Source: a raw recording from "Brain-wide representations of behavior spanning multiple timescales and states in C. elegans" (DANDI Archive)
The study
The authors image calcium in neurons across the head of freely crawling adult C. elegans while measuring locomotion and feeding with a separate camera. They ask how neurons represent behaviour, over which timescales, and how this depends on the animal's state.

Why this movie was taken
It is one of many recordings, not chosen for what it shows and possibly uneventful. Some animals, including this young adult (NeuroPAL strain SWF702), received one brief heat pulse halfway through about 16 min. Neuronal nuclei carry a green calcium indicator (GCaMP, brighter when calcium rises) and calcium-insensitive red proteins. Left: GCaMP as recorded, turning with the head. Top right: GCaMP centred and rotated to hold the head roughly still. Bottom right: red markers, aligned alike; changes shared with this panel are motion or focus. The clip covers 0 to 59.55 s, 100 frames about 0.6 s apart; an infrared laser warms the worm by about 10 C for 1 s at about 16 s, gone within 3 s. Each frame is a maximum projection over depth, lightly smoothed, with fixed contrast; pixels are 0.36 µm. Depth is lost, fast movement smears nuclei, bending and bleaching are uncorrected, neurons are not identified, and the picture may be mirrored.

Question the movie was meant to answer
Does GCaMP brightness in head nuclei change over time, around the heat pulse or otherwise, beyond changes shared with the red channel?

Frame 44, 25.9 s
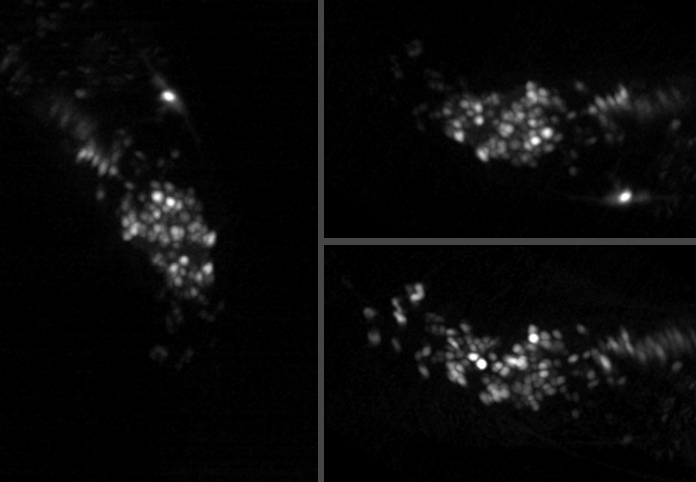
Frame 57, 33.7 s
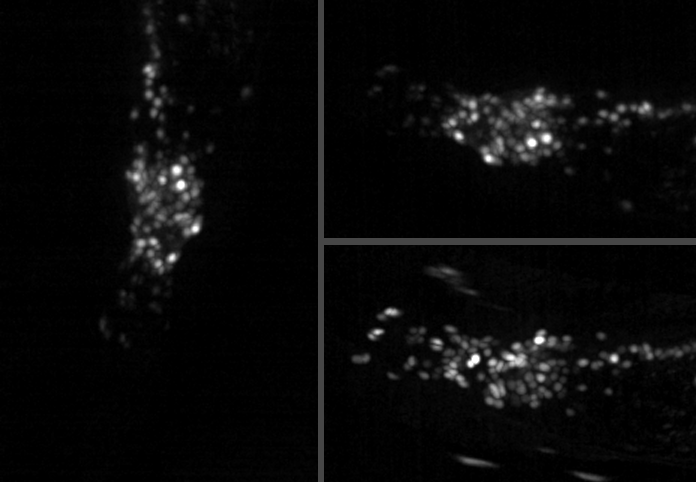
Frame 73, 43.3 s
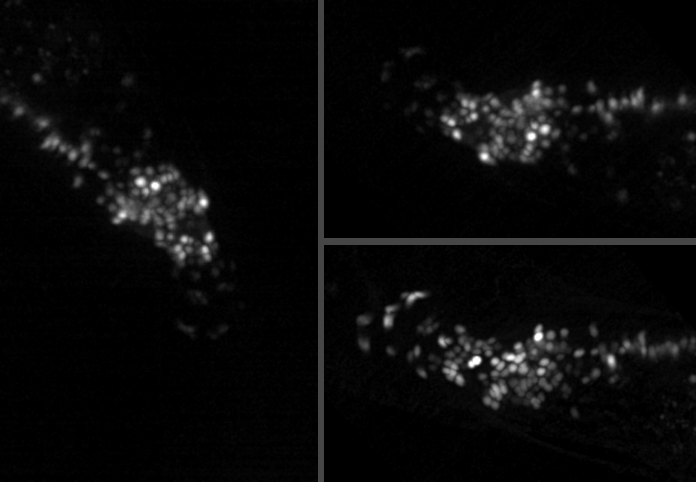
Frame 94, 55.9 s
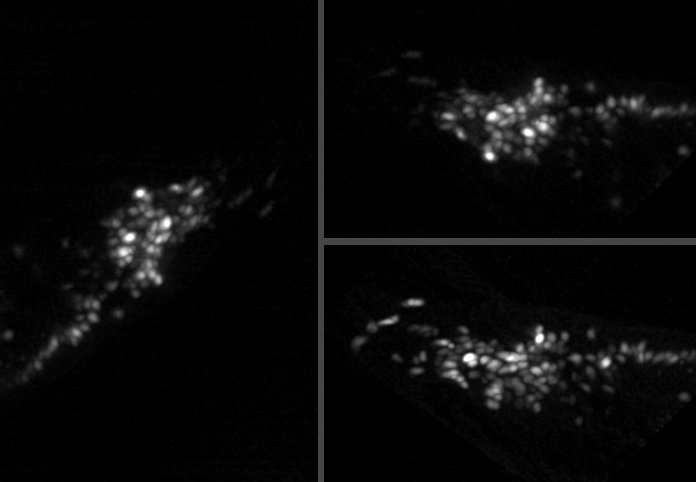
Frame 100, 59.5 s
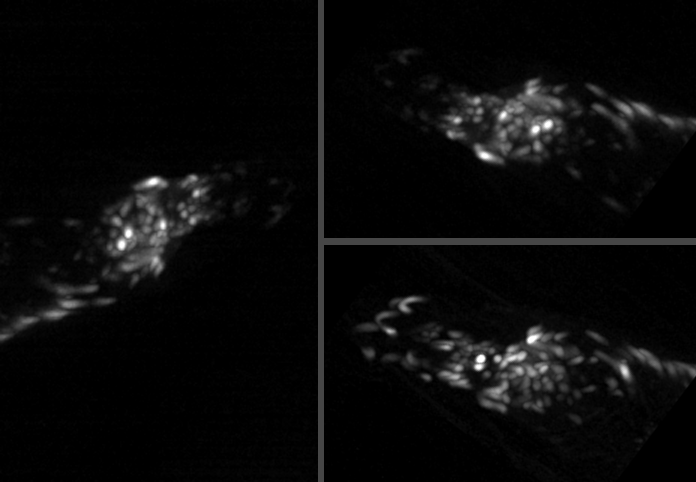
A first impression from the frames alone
The middle nucleus outlasts each reversal by seconds and is brighter after the longer one. Seen: after the logged 1.8 s reversal it stays raised until about 25 s and then fades. In the logged 6.6 s reversal it keeps climbing, dominates the head at 50.5-52.3 s, and is only about a tenth dimmer at the end, while the forward cells are already bright. It also faded over the first 10 s of the clip, as it would after an earlier reversal. Inference: the cell may integrate reversal duration or keep a memory of recent backing, rather than mark travel direction moment by moment. Slow nuclear calcium or GCaMP decay could produce the same course.

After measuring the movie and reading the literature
One reversal-memory cell is probably two neighbours
A bright spot in one worm's head that seemed to glow longer after a longer bout of backing up is probably two adjacent nerve-cell nuclei, each dominating after a different one of the two reversals, so it gives no evidence that one cell stores how long the worm reversed.

The deciding test, following the nuclei through depth or in identified traces, could not be run here, and duration scaling rests on two reversals in one worm. The first reader saw one nucleus that stayed bright after a 1.8 s reversal and became brighter after a 6.6 s one, and proposed a memory of backing.

The brightening is real in both reversals. A moving ROI rises from about 550 to 800-900 raw units at 18 s, stays high to 25 s, falls to about 350 by 29 s and reaches the display ceiling at about 50.5 s. Red markers do not share this course.

The spot is probably not one nucleus. Relative to its red neighbours, the green peak moves about 8 px (3 um) between 18-27 s and 53.5-60 s, while 12 of 13 red landmarks move less than 4 px. In a two-spot fit the lower-right spot Q leads in 9 of 12 usable frames after the first reversal, and the upper-left spot P in 13 of 13 from 47.5 s on. Patches agreeing in red (0.71-0.90) disagree in green (0.05-0.60).

Some measurements go the other way. P leads in 3 of 12 first-episode frames. The detector separated the two spots in 2 of 9 late frames but in none of 10 first-episode frames; there the pair is seen only by eye (frame 46). The peak assigned to P itself wanders about 4 px. I therefore hold two nuclei at about 75%, and roll or registration error at about 20%.

The maximum projection could itself have produced the finding: it discards depth, overlays neighbours and, with fixed contrast, clips the second peak (up to 43 pixels), so its height and decay are unknown. Even for one nucleus, heat, duration and the following turn all differ between the two reversals.

Slow indicator decay does not easily explain the first plateau: one neighbour active in both reversals lost its rise by 22-25 s while Q stayed high. For P this is untestable. Links of P to the turn and of Q to heat are untested causes; Q was also raised at 0-10 s without heat, and three movies without heat gave excesses overlapping the three with heat.

Elsewhere, 1 of 3 scanned worms had reversal cells with a 4-6 s tail, and the clearest was not brightest after the longest reversal. The nearest paper opened, PMC13246447, already plots RIM by reversal length and describes turn-direction coding. Nothing new is established beyond it. The source paper was not opened, so what it plots is unchecked.

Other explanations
(1) One nucleus displaced by head roll or registration error: about 20%. For: the 4 px wander, no resolved pair at 18-27 s. Against: stable red landmarks, an along-head component of the shift. (2) One cell integrating reversal duration: about 5%; 2 reversals, confounded with heat and the following turn, second peak clipped. (3) Slow nuclear GCaMP alone: for Q disfavoured by 1 neighbour (n187) that fell from 688 at 18-19.5 s to 326 at 22-25.5 s while Q stayed at 811; another neighbour (n197) showed no clear rise and is uninformative. For P untestable: clipped, and n187 also declines slowly there (678 to 526). (4) P linked to the turn after the reversal: possible, about 30% as the account of P; heading moved from about 70-107 deg to about -10 to -56 deg after the second reversal only, 1 event, noisy estimate. (5) Q linked to heat: about 15%. Against: Q was raised at 0-10 s without heat, and the identical scan gave overlapping excesses without heat (285, 98, 241) and with heat (295, 257, 435). (6) Motion, focus or bleaching as the whole cause: rejected; red and neighbours do not share the course.

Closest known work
Nearest opened: PMC13246447 (passages read; same group, identified neurons). RIM is active throughout reversals and plotted split by reversal length (738 reversals); SAAV ramps in reversals and predicts turn direction; SMDV, RMDV and RIV differ between ventral and dorsal turns. Same: reversal- and turn-linked activity. Differs: identified cells and many reversals, against 2 reversals in 1 worm with no names here. Left as new: nothing established. PMC13277833 (passages read): ADA, AVH and PVQ integrate repeated aversive stimuli, with AVH and PVQ persisting about a minute or more; longer timescale, not tied to reversal duration. PMC8139836 (abstract only): motor-state corollary discharge in AIY. PMC5142811 (abstract only): pan-neuronal imaging of thermal responses.

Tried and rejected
Dense optical flow with one moving ROI gave a seamless trace but hid the position change, since the ROI can jump between neighbours; a fixed flow ROI also gave a late Q-site spike near 51.7 s, probably P. Identity therefore rests on locally affine-registered frames and raw crops. The first such attempt kept no frames at 82-89 s above its quality cut; later only 4 registered at 47.5-53 s. Peak and decay ratios were abandoned because of clipping. The heat-cell scan was rejected because movies without heat gave similar excesses. Heading from principal axes flips sign in several frames.

